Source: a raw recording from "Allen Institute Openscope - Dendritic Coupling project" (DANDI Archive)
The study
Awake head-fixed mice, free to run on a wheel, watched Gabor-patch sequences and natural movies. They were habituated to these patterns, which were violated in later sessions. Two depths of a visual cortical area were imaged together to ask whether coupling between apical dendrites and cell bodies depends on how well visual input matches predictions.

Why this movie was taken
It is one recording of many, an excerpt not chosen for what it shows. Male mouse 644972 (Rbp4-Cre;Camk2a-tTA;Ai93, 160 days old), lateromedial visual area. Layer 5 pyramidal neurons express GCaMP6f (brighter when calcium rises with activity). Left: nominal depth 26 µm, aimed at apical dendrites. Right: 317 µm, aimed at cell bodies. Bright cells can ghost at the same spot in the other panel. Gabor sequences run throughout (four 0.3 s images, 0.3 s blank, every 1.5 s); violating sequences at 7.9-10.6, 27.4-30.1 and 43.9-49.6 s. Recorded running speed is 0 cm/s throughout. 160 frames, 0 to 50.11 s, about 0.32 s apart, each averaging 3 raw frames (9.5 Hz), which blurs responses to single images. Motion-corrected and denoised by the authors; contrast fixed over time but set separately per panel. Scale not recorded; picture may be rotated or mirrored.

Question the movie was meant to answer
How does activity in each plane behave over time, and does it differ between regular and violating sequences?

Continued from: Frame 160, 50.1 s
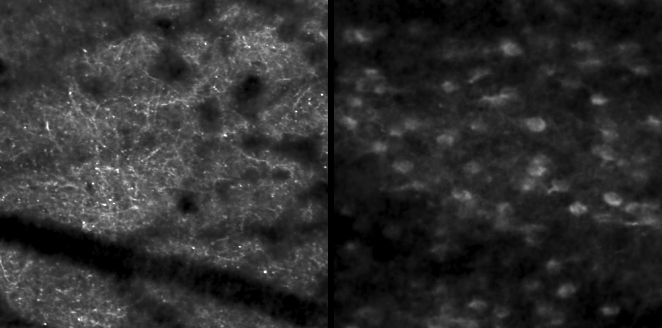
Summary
Layer 5 pyramidal neurons combine largely feedforward and local input near the soma with feedback arriving in the apical tuft. Somatic spikes spreading upward or dendritic spikes can raise tuft calcium. Here GCaMP6f shows sparse, staggered firing: most somata stay near baseline while a few flare for under a second or so, as at 6.9, 7.9, 12.0, 17.3, 23.0, 32.1, 40.0 and 46.6 s.

One central neuron dominates, bursting around 9.8, 11.7, 12.9, 16.1, 32.5, 34.0, 36.9, 41.6 and 43.2 s. Its calcium takes seconds to clear, with one long decline from 16.1 to about 26 s. A fixed set of tuft segments brightens with five of these bursts (11.7, 12.9, 16.1, 34.0, 36.9 s), weakly and only in part at 41.6 s, and not at 9.8, 32.5 or 43.2 s. The segments often fade sooner than the soma, probably because thin processes clear calcium faster. Other branches switch on without an obvious sampled soma at 24.6, 38.1 and 49.5 s, and the widest tuft event, at 36.9 s, adds branches that never join another central burst. From 43.9 s activity passes among hooked, low, edge and corner neurons, and by 50.1 s the central soma is close to its starting level.

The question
The movie answers partly. It shows clearly how each plane behaves: brief, cell-specific somatic events and brief tuft events in recurring groups of branches, sometimes coincident (12.9, 16.1, 33.7, 36.9 s). It does not settle whether violation changes them. Outside the central neuron, deep-plane activity was lowest in the first two violating periods and highest in the third, so there is no consistent direction; tuft activity was about equal overall (active area only 9% larger in violating sequences). New tuft events around the fourth image and blank were somewhat more common in violating sequences, but this rests largely on one sequence (45.1 s) and would not survive correction for the comparisons made. Violating periods held one large central burst (9.8 s) and a small one (29.6 s), a tuft branch and two somata (28.0–28.7 s), rapid turnover among somata (45.1–48.2 s) and a tuft event (49.5 s). Similar events, and most central bursts, occurred during regular sequences. Three short violating periods, frame averaging, overlapping processes and unknown branch ownership could hide a modest or cell-specific effect, or a change in coupling.

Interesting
First, all nine large bursts of the central neuron peak about 0.4–0.8 s into a sequence at 1.5 s spacing, which is unlikely by chance (p about 0.001). This suggests drive by the first images. In a related V1 study each image kept its patch positions but changed orientation between sequences (PMC10860604); if so here, orientation could explain why most sequences evoke no burst. The corner neuron shows no reliable phase: it peaks late at 19.5, 21.1, 28.7 and 48.2 s but early at 47.3 s. I noticed the timing afterwards, so many repeats with shuffled image order should test it.

Second, the same tuft segments recur with the central soma, yet stay silent in three strong bursts. They may be its own branches, reached only by high-frequency spikes or when dendritic inhibition allows; in V1 about 40% of somatic transients fade before the tuft (PMC6974354). The recurrence is secure; ownership is not, and saturation hides burst size. Tracing the filled neuron and imaging faster, without saturation, while manipulating dendrite-targeting interneurons would test this.

Third, tuft groups brighten without a sampled somatic rise (24.6, 49.5 s), and one edge branch recurs near sequence boundaries. Local dendritic spikes are possible, but tuft events without somatic ones were rare in V1 (PMC6974354), so unsampled somata are more likely. Sparse labelling with simultaneous imaging of identified soma, trunk and tuft would separate them.

